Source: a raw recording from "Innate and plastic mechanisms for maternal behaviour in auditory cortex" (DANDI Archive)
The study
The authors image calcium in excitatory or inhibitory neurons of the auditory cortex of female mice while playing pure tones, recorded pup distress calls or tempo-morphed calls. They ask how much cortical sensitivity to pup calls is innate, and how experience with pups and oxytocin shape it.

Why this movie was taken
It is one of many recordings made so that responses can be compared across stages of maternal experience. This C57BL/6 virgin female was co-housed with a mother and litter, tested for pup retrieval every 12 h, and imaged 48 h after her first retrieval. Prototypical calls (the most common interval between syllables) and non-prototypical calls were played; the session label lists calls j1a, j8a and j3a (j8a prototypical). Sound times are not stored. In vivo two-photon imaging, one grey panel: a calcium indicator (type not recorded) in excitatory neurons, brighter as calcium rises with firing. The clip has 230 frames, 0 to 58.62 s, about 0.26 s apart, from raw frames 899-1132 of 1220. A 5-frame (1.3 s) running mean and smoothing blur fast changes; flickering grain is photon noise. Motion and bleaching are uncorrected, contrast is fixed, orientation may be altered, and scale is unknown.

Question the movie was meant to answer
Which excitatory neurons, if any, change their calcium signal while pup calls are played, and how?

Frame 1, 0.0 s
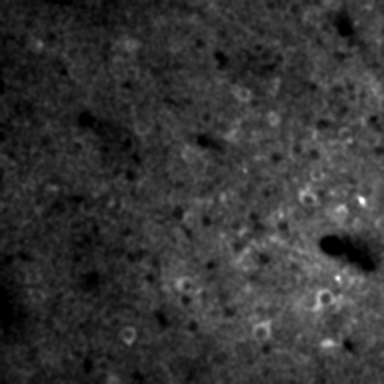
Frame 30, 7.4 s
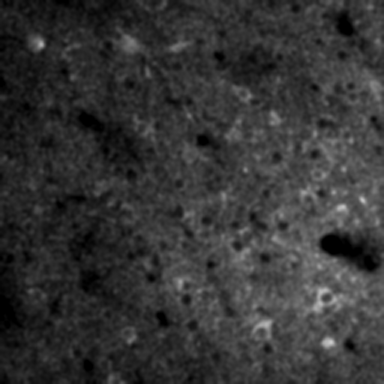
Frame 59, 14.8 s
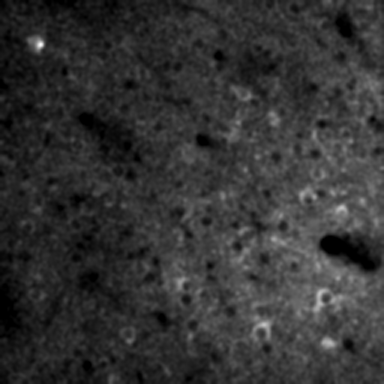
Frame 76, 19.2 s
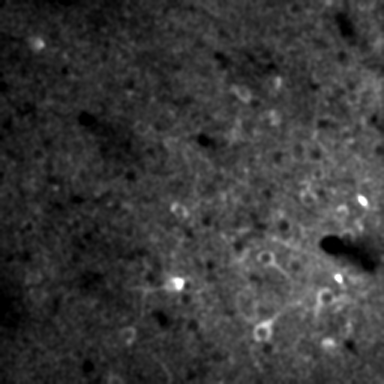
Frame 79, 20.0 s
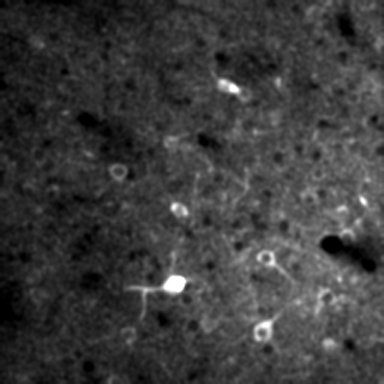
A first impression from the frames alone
The distant compact bodies and the upper-left arbor often light in the same episodes. Seen: the two bodies flash around 4.1-5.1 s as the arbor starts to light, at 48.1-49.1 s as it peaks, at about 55 s when its side processes light briefly, and at 58.6 s when arbor and bodies reappear together. The notes treat them as separate. The match is partial: the bodies flash near 18.7 s without the arbor, and the arbor is lit at 24.6 s and 44.8-46.8 s without clear bodies. Inference: both may receive a shared input such as a call or a network state, or belong to one ensemble. With so few episodes, chance is a real alternative.

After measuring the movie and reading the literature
Link between two distant cell signals stays unproven
Two bright spots beside a blood vessel flashed together in all 8 of their strong flashes and may be parts of one nerve cell, but a far-off branching structure was active in only 4 of those 8, too few to show a link.

Two tests this claim needs cannot be run: full-length raw traces and alignment to sound times. Those that could be run do not establish a link.

The first reader saw two compact bodies beside the large vessel sometimes lighting with a branching structure far away. The flashes and the listed overlaps are real. In still-plane frames of the main clip, 3 of 4 strong body flashes overlap arbor activity; in a baseline recording of the same mouse, which proved to show the same field, 1 of 4 do: 4 of 8 in all. Five of 10 arbor episodes overlap the bodies.

Is this more than chance? Overlap in the main clip is 12 frames against 6.0 expected (p=0.069), vanishing at a stricter threshold; at baseline it is 4 against 2.4 (p=0.31). Level correlation is 0.18 (p=0.21) in the main clip and 0.02 (p=0.37) at baseline. Two results point the other way. Rises correlate at 0.28 (p=0.006), but only 0.13 (p=0.145) without the final event cut off by the clip's end. The diffuse patch alone correlates with the bodies at 0.33 (p=0.026), almost independent of lag, as slow drift would give. A modest link cannot be ruled out.

The two bodies are not independent witnesses. They flash together in 4 of 4 strong flashes in each recording, r=0.94-0.95, with further small spots, and one looks like a branch point at baseline. The nearest opened paper finds r=0.92 among branches of one neuron in a plane (PMC6974354). I infer one neuron's processes, at about 75%. Correlation alone is not decisive: 78 of 2,168 other distant pairs exceed 0.8, and saturation hides amplitude differences. Anatomy is untested.

Could processing produce the overlap? The 1.3 s running mean (0.8 s at baseline) widens each flash, so it can turn near misses into overlaps and inflates level correlations; it does not create flashes. Taking 230 of 1220 frames leaves few events and truncates the last. Fixed contrast clips the brightest pixels. Single-plane imaging can make one cell look like several spots. The arbor's longest bout follows the large movement, and the baseline overlap comes as another begins, so plane shifts may contribute.

What is seen is occasional overlap between two signals; shared input, ensemble membership and call response are untested. This applies to one pair in one mouse. The source paper was not readable; the record does not mention it.

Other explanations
1. Shared pup-call drive on some trials: about 12%. Cannot be tested, as sound times are not stored. For: the main-clip overlaps above. Against: 4 of 8 body flashes and 5 of 10 arbor episodes stand alone.
2. Network or arousal state: about 10%. Bodies' rises correlate up to 0.43 with some other unit; bodies-arbor ranks at the 76th percentile for level and 92nd for rises among 378 unit pairs, so about 8% of pairs exceed it on rises. No pupil or running record.
3. Motion or focus: about 8% as the cause of joint flashes. Bodies r=-0.06 with shift size; arbor 0.63, because its main bout at 44.8-49.9 s follows the movement (-0.38 within 0-30 s). The baseline overlap at 32.5-33.8 s comes at or just before a large movement starting near 34 s. Axial position itself was not measured. 
4. Bodies and arbor are one neuron: under 3%; r=0.18 against 0.80-0.97 within the arbor.

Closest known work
PMC6974354 (passages opened), the nearest: tuft branches of one layer 5 neuron seen in one plane correlate at r=0.92, under 3% branch-specific events. Same: separate pieces in one plane moving together at r above 0.9. Differs: sparse label in V1, anatomy reconstructed; here none. Nothing is left as new for the two bodies.
PMC12121936 (passages opened): branches of one cell leave and re-enter the plane, appear as far-apart ROIs, and are grouped by correlation. Same problem; tested there on hippocampal axons.
PMC12685297 (passages opened): spatially intermingled co-tuned ensembles in mouse auditory cortex; context for a real bodies-arbor link, but uses tones and optogenetics.
PMC6737089, PMC10499203, PMC13326863: abstracts only; population events, locomotion, whisking.

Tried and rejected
Level, per-segment, lag, rise and rise-coincidence tests, unit-pair ranking, motion regressors; thresholded episode overlap, per-flash counts, saturation and distant-pair controls. p=0.006 was one of several tests and failed without the truncated last event. The rise detector picks small wiggles, so its chance count is high; a check replaces it. Allowing moving frames at baseline raises rise coincidences to 8 of 12 against 6.2 expected, p=0.20. I withdraw an earlier statement that many unit pairs are as strongly related; the figures are in rivals.

